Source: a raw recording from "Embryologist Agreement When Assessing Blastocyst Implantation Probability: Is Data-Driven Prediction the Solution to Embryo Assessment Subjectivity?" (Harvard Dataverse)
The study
Embryologists and a data-driven model graded videos of human IVF embryos for implantation probability, and agreement between assessors was examined. There are no treatment or control groups. This embryo's grade and outcome are not given.

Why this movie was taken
It is one recording of many, collected as material for grading and not chosen for any particular event. It shows one living human embryo in a round culture microwell of a time-lapse incubator (EmbryoScope-type, inferred). Grey is label-free transmitted light at one focal plane; there is no fluorescent marker. The large ring is the well wall. 471 frames, about 15 min apart (slightly uneven), run from 0.7 h to 118.0 h on the instrument's clock; frame 100 = 25.4 h, 200 = 50.4 h, 300 = 75.2 h, 400 = 100.2 h. Clock zero is not stated (inferred: insemination). Insemination method, culture conditions and pixel size are unknown. The compressed source was shrunk from 500 to 360 px, with corner labels blanked, one fixed contrast and no registration. Abrupt whole-field changes of position, focus or brightness are probably from the instrument or dish handling. Single-plane imaging hides out-of-focus parts.

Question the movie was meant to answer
How does this embryo change over the recording, when, and what could an assessor judge from it?

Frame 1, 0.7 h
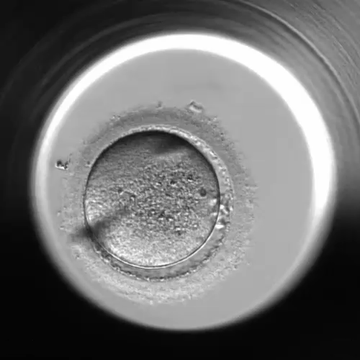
The system is a single human egg cell, probably just inseminated, inside its zona pellucida, the glycoprotein coat that sperm bind and that later holds the cleaving cells together. The egg carries nearly all the maternal mRNA, protein and mitochondria needed for the first divisions. In human embryos generally, sperm-triggered calcium oscillations finish meiosis II, a second polar body is released, two pronuclei form and meet, and cleavage follows at about a day. Major genome activation comes around the four- to eight-cell stage, then compaction and a fluid-filled blastocyst by about day five. The recording spans that window, so the timing and evenness of these steps are what an assessor can grade.

At 0.7 h the egg is one round, undivided cell, with organelle-rich coarse granules gathered centrally and a smoother cortex. No pronuclei are visible, as expected so soon after insemination, so fertilisation cannot yet be confirmed. Small refractile bodies in the perivitelline space on one side are probably a first polar body, perhaps fragmented, though debris is possible. A dark spot in the nearby cytoplasm may be a lipid-rich inclusion. The surrounding cumulus cells are largely gone, which at this hour would fit ICSI, but the method is unknown.

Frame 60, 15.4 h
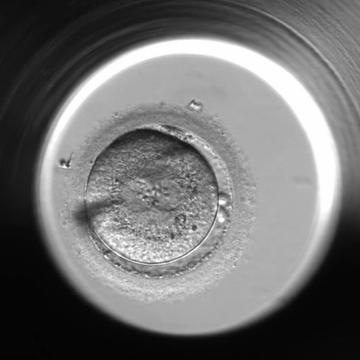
The egg has become a zygote: two touching pronuclei near its centre are strong evidence of normal two-pronuclear fertilisation, filling the gap left at 0.7 h. At about 2.0 h, within one quarter-hour frame, a body appears between the zona and a newly flattened stretch of cortex and then persists; it is probably the second polar body, released as meiosis II ended, and slightly early against published means near 3 to 3.5 h (PMC7558907). The rounded bodies elsewhere in the perivitelline space fit first polar body fragments.

The pronuclei are first faintly discernible around 9 h, close to published times, clear and already touching but slightly off-centre by about 11 h, and central by 15.4 h. In human zygotes, the sperm centrosome's microtubule aster and dynein draw them together. Their nucleolar precursor bodies now cluster at the shared border, a polarised pattern linked to chromatin gathering there before mitosis. Coarse granules have left the centre and surround the pronuclei, suggesting cytoskeletal reorganisation. The dark inclusion seen at the start stays near the cortex and fades after about 10 h, while a separate dark spot, visible beside it since about 9 h, remains; the first may have left focus. DNA replication is probably under way, but is not visible here.

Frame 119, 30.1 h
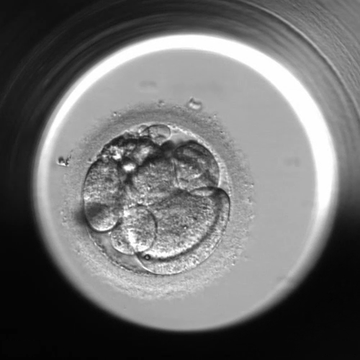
The embryo has entered mitosis and cleaved very early, into two sisters that look alike at first but then diverge. The pronuclei vanish between 16.9 and 17.2 h, so their envelopes have broken down to let one spindle take both parental chromosome sets. By 19.4 h a furrow, in animal cells generally cut by an actomyosin ring, has made two blastomeres. Published means are about 22 to 24.5 h for pronuclear loss and 24 to 28 h for two cells (PMC7558907, PMC7365527). Because the pronuclei appeared at a usual hour here, their visible phase was short.

One sister is blebbing near the furrow by 19.9 h and between 20.9 and 22.4 h breaks into several unequal bodies and small fragments, while its large partner stays whole through 27.9 h. A second division within 5 h of the first is scored as rapid cleavage (PMC10772106), so this is probably rapid cleavage, shedding of cytoplasm, or both; spindle or cortical faults could underlie it.

At 28.2 h the large cell divides within one frame, about 9 h after the first furrow and close to a normal two-cell stage, giving two big overlapping cells. Small fragments still cluster on one side at 30.1 h. Without visible nuclei, blastomeres and large fragments cannot be counted reliably, but an assessor would probably mark down this asynchrony and fragmentation.

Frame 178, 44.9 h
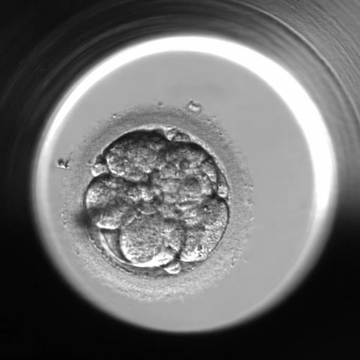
The embryo has gone through another round of cleavage, and its large cells have become a cluster of smaller, more similar ones. The two big overlapping blastomeres keep their outlines through 38.9 h, then are replaced by several smaller bodies between 39.1 and 39.4 h. Their interval of about 11 h fits a normal early cell cycle, supporting the earlier reading that the large cell truly divided at 28.2 h.

The other lineage reshapes earlier: by 35.1 h a large smooth body occupies the former fragment-rich side, and fewer small fragments remain in view. Blastomeres may have resorbed some, or cells may have moved over them.

From 42.4 h the arrangement changes little, probably interphase. About six to eight sizeable bodies are visible, more than the usual four at this age, but early irregular cleavage may inflate that count. Distinct cell boundaries show no compaction yet. An assessor would see continuing division, but should not read the high count as simply faster development.

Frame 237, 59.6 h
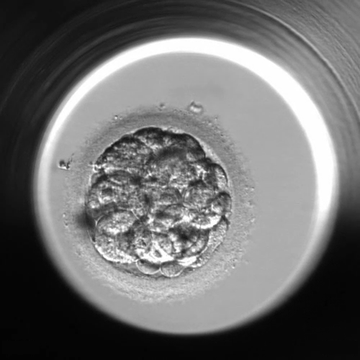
The embryo keeps cleaving, but in separate bursts and with heavy fragmentation, so its cells are out of step. Nothing much moves until 47.4 h, supporting the interphase reading. By 49.9 h the upper and left blastomeres have given way to many smaller bodies, about 8 to 10 h after the previous round, while the lower cells stay large. Small beads then line the zona, too small and too numerous to be blastomeres alone, so division and cytoplasmic shedding probably occurred together. A large lower cell keeps its outline at 54.6 h and is replaced by smaller bodies by 57.1 h, a second, later burst.

At 59.6 h unequal bodies fill the space inside the zona, still rounded and distinct. Compaction, which depends on E-cadherin adhesion and cortical tension, is therefore not evident. In human embryos major genome activation falls around now, but it is invisible here. An assessor could score asynchrony and fragmentation, but not a trustworthy cell count.

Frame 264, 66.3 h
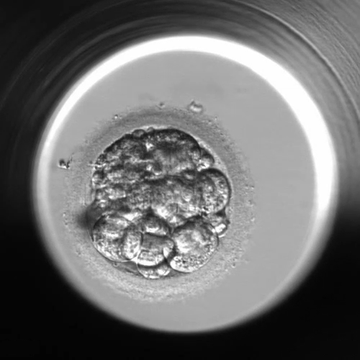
The embryo's cells stay restless for several hours, then a group of them rounds up. From 59.6 to 64.1 h the lower cells keep changing outline and press into irregular, flattened shapes, which suggests active actomyosin cortices; division, blebbing or migration could all contribute. At 65.1 h lower cells start to regain clear edges, and by 66.3 h several large, smooth blastomeres bulge there and at one flank, overlapping smaller bodies. The fast change probably reflects raised cortical tension, either mitotic rounding or recovery after division, but no furrow or nuclei show which.

These cells look larger than many of the bodies at 59.6 h, some of which were therefore probably lobes of bigger cells, or fragments since resorbed or moved out of focus. The clearest rounded cell is about 70% as wide as the large lower cell seen just before 55 h, so roughly a third of its volume if both are spherical. That fits a real division having happened since, with some further loss or unevenness. The opposite half remains coarse and fragment-rich. Rounding away from neighbours is the reverse of compaction, so the earlier crowding was not its stable onset.

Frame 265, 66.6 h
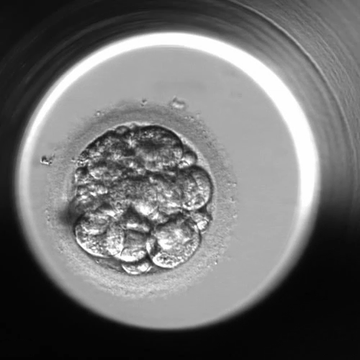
The embryo holds its arrangement over this quarter-hour. Well, zona and embryo all shift together, so this is a dish or stage movement rather than cell migration. The large rounded blastomeres at the lower side and flank keep their places and approximate sizes, and the opposite half stays coarse and fragment-rich.

Among the lower cells, the borders of the overlapping smaller bodies look slightly softer and less round. Cortical tension may be starting to relax, but a small change in focus or overlap would look the same, so I would not call it an event. No new furrow or daughter pair appears. The rounding at 66.3 h therefore lasted at least one more frame and was not a momentary flicker, though this does not settle whether it was mitotic rounding or recovery after division. The lower cells' outlines remain scalloped and distinct, so compaction is still not evident, and an assessor gains no new grading information here.

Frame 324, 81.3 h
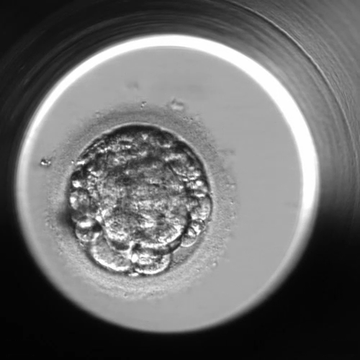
The embryo has divided again and begun to compact, incompletely. The large lower blastomeres seen at 66.3 h stay rounded for about four hours more, then give way to more, smaller bulges in a burst at about 70 to 71.5 h. That outlasts the roughly two hours from pronuclear loss to furrow at the first cleavage, so the earlier rounding was probably mostly not mitotic, but the resting shape of cells not yet adhering. By 74.1 h most cell borders have blurred and the cells have drawn into one mass, whose edge is smoothest at 76.3 h. In mouse and human embryos, E-cadherin contacts and rising actomyosin tension at the cells' outer surfaces pull cells together this way, preparing for inside and outside lineages. The onset is early against a published mean near 89 h (PMC12477988).

The mass leaves out many small bodies, which now line the zona; most are probably fragments, some perhaps whole cells. A cleft crosses the mass at 78.8 h, and by 81.3 h two sizeable bodies bulge beneath it, suggesting local loosening, cell exclusion or division. No cavity is evident. An assessor could score partial compaction with substantial excluded material.

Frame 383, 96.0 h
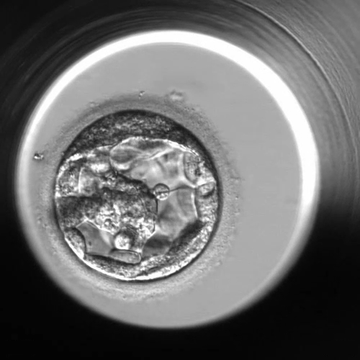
The embryo has become a blastocyst: its outer cells now seal in and pump fluid, well ahead of the published mean of about 100 h for the first visible cavity (PMC12477988). The mass stays largely solid to 86.3 h, and a clear angular cavity opens on one flank by about 87 h. From about 89 to 91 h it narrows and breaks up while the embryo still fills the zona and its outline does not shrink, so cells shifting across the plane explain this better than collapse. It then grows quickly, with a second pocket by 93.5 h. In mammalian embryos, Na⁺/K⁺-ATPase draws water in behind tight junctions. By 96.0 h that pressure has probably stretched the zona, whose inner diameter is roughly 15% wider.

Flattened cells line much of the zona, a forming trophectoderm, while a granular cluster projecting inward is probably the inner cell mass. Thin strands cross the cavity, probably stretched cell contacts. The dark granular crescent could be trophectoderm or excluded material.

The beads along the zona flatten as the cavity opens and are no longer distinct. They may have been drawn into the outer layer or only pressed flat between it and the zona; one plane cannot tell. An assessor could score early expansion, though ICM quality remains uncertain.

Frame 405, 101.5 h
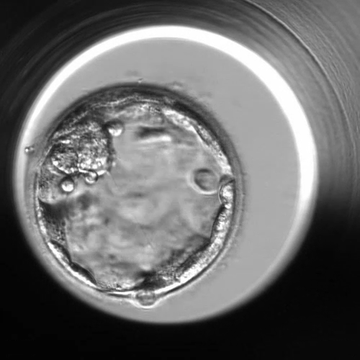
The blastocyst is expanding fast and may be starting to hatch. Its inner diameter grows by about 20% in 5.5 h, roughly 70% more volume if spherical, while the zona thins markedly. Continued fluid pumping behind a well-sealed trophectoderm would explain this, with no collapse visible.

The inner cluster draws back from mid-cavity into a compact, rounded group on one flank by 101.5 h, which strengthens its reading as inner cell mass. Strands tethering it to the opposite wall thin and mostly disappear, as expected of cell contacts or filopodia-like bridges stretched by the growing cavity. The dark crescent thins with expansion, favouring stretched trophectoderm over excluded material.

By 99.8 h a small body bulges outward at the lower edge and persists. It is probably trophectoderm herniating through a weak point or opening in the zona; pressure, proteases or an ICSI puncture could contribute. An assessor could now score full expansion and a distinct inner cell mass, despite irregular cleavage.

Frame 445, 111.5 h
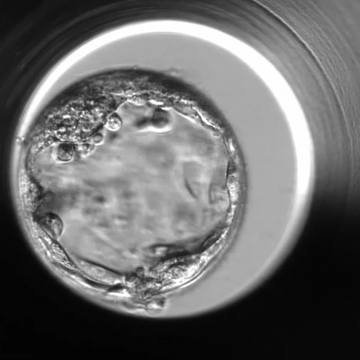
The blastocyst shrinks twice, refills and ends larger than before, while hatching stays partial. At 102.0 h it contracts by about 6% in diameter, nearly a fifth of its volume if spherical, and regrows by 104 h. After a slow decline from about 104.5 h it then drops sharply: by 105.8 h, within one frame, the main body has lost over 20% of its diameter, roughly half its volume, and its trophectoderm has peeled from the zona along one side. That is around the published 50% cut-off between contraction and collapse (PMC6993169). Trophectoderm cells thicken and bulge inward, and the zona recoils into a thicker coat. Fluid probably escaped through briefly opened junctions or the herniation site, with actomyosin contraction helping. Refilling is under way by 106.5 h and nearly complete by 108.3 h, so the epithelium resealed and kept pumping; by 111.5 h expansion exceeds that at 101.5 h.

Clear rounded bodies outside the zona enlarge at 101.8 h, one frame before the first contraction, and persist through the collapse, supporting a breach. Their changing number and size suggest blebs or vesicles rather than steady cell exit, though granular cells crowd the inner side by 111.5 h.

The inner cell mass flattens against the wall from 103.3 h and stays broad, with small rounded bodies at its edge, probably fragments or shed cells. An assessor could score strong re-expansion, but also repeated shrinkage and a less compact ICM than at 101.5 h.

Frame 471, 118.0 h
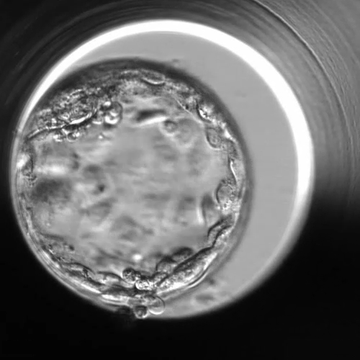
The blastocyst keeps inflating, more slowly and without another collapse. Its diameter grows by roughly 5%, about 15% more volume if spherical, mostly by 114.8 h, so the trophectoderm stays sealed and pumping while stretch and any leakage probably approach balance.

Along the flank opposite the inner cell mass, trophectoderm cells increasingly bulge into the cavity. Some rounded ones, clear from 115.8 h, could be mitotic, but stretched cells bulging around their nuclei would look similar. The inner cell mass changes from a thick, coarse cluster into a flatter lens with a smoother cavity-facing edge. Spreading fits this, but rotation or focus may contribute; hypoblast formation cannot be inferred. Small bodies persist beneath it, probably fragments or shed cells.

Outside the zona, rounded bodies change shape between frames without a large herniation, supporting blebbing at a narrow breach. An assessor could score a highly expanded, early-hatching blastocyst with a many-celled trophectoderm and a discernible but flattened ICM, balanced against irregular cleavage; implantation remains unknown.

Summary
A human embryo divides a fixed volume of egg cytoplasm, makes its cells adhere, then seals an outer epithelium that pumps fluid inward. Here an undivided egg (0.7 h) gained a probable second polar body at 2.0 h and showed two central pronuclei by 15.4 h, which had gone by 17.2 h. A furrow had formed by 19.4 h, but one sister broke into unequal bodies between 20.9 and 22.4 h while the other divided at 28.2 h. Further asynchronous cleavage and fragmentation followed near 39 h, 48-50 h, 55 h and 70-71.5 h. Partial compaction began by about 74 h, loosened locally by 81.3 h, and a cavity opened by about 87 h. By 96.0 h a forming trophectoderm and probable inner cell mass were present. Expansion thinned the zona, and a small body bulged outside it by 99.8 h. The blastocyst contracted briefly at 102.0 h, collapsed at 105.8 h with loss of roughly half its volume, had mostly refilled by 108.3 h and kept growing. By 118.0 h its inner diameter was about 1.5 times the original zona's, roughly 3.5-fold in volume if spherical.

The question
The movie answers this partly. It clearly shows the sequence and approximate timing from zygote (9-15.4 h) through irregular cleavage (19.4-28.2 h), compaction (74-76 h) and cavitation (about 87 h) to expansion, collapse (105.8 h), re-expansion and probable early hatching (99.8-118.0 h). An assessor could weigh early unevenness, fragmentation and the collapse, which one series links to lower implantation (PMC6993169), against early cavitation, strong re-expansion, a many-celled trophectoderm and a discernible but flattened inner cell mass. Reliable cell counts after 22.4 h, the fate of fragments and inner cell mass quality remain unclear in one plane. Stage comparisons depend on clock zero being insemination; the polar body at 2.0 h and pronuclei near 9 h lie fairly close to published times (PMC7558907) and support that, so the early first cleavage is probably real. Chromosome content and implantation potential cannot be seen, and no grade or outcome is given.

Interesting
First, irregular cleavage at 19.4-22.4 h, after a short pronuclear phase, did not prevent a blastocyst. The disrupted lineage may have been excluded, resorbed or rescued. I am fairly sure of the irregularity but not its cause; in donated research embryos, live chromatin and membrane imaging with later single-cell sequencing could trace descendants and their chromosomes.

Second, strands crossed the cavity at 96.0 h, one carrying a rounded body, and mostly disappeared by 101.5 h. They could be stretched contacts left by cavitation, or active projections linking inner cell mass and trophectoderm. The strands are clear, their role is a guess; membrane and actin imaging, then laser cutting, could distinguish these.

Third, bodies outside the zona enlarged at 101.8 h, one frame before the first contraction, and persisted through the deeper collapse at 105.8 h. They may be pressure-driven blebs at a narrow breach, which could also vent fluid. I am moderately sure of the breach, less of its link to collapse; fluorescent dextran in the medium, junction imaging and faster z-stacks would test it.

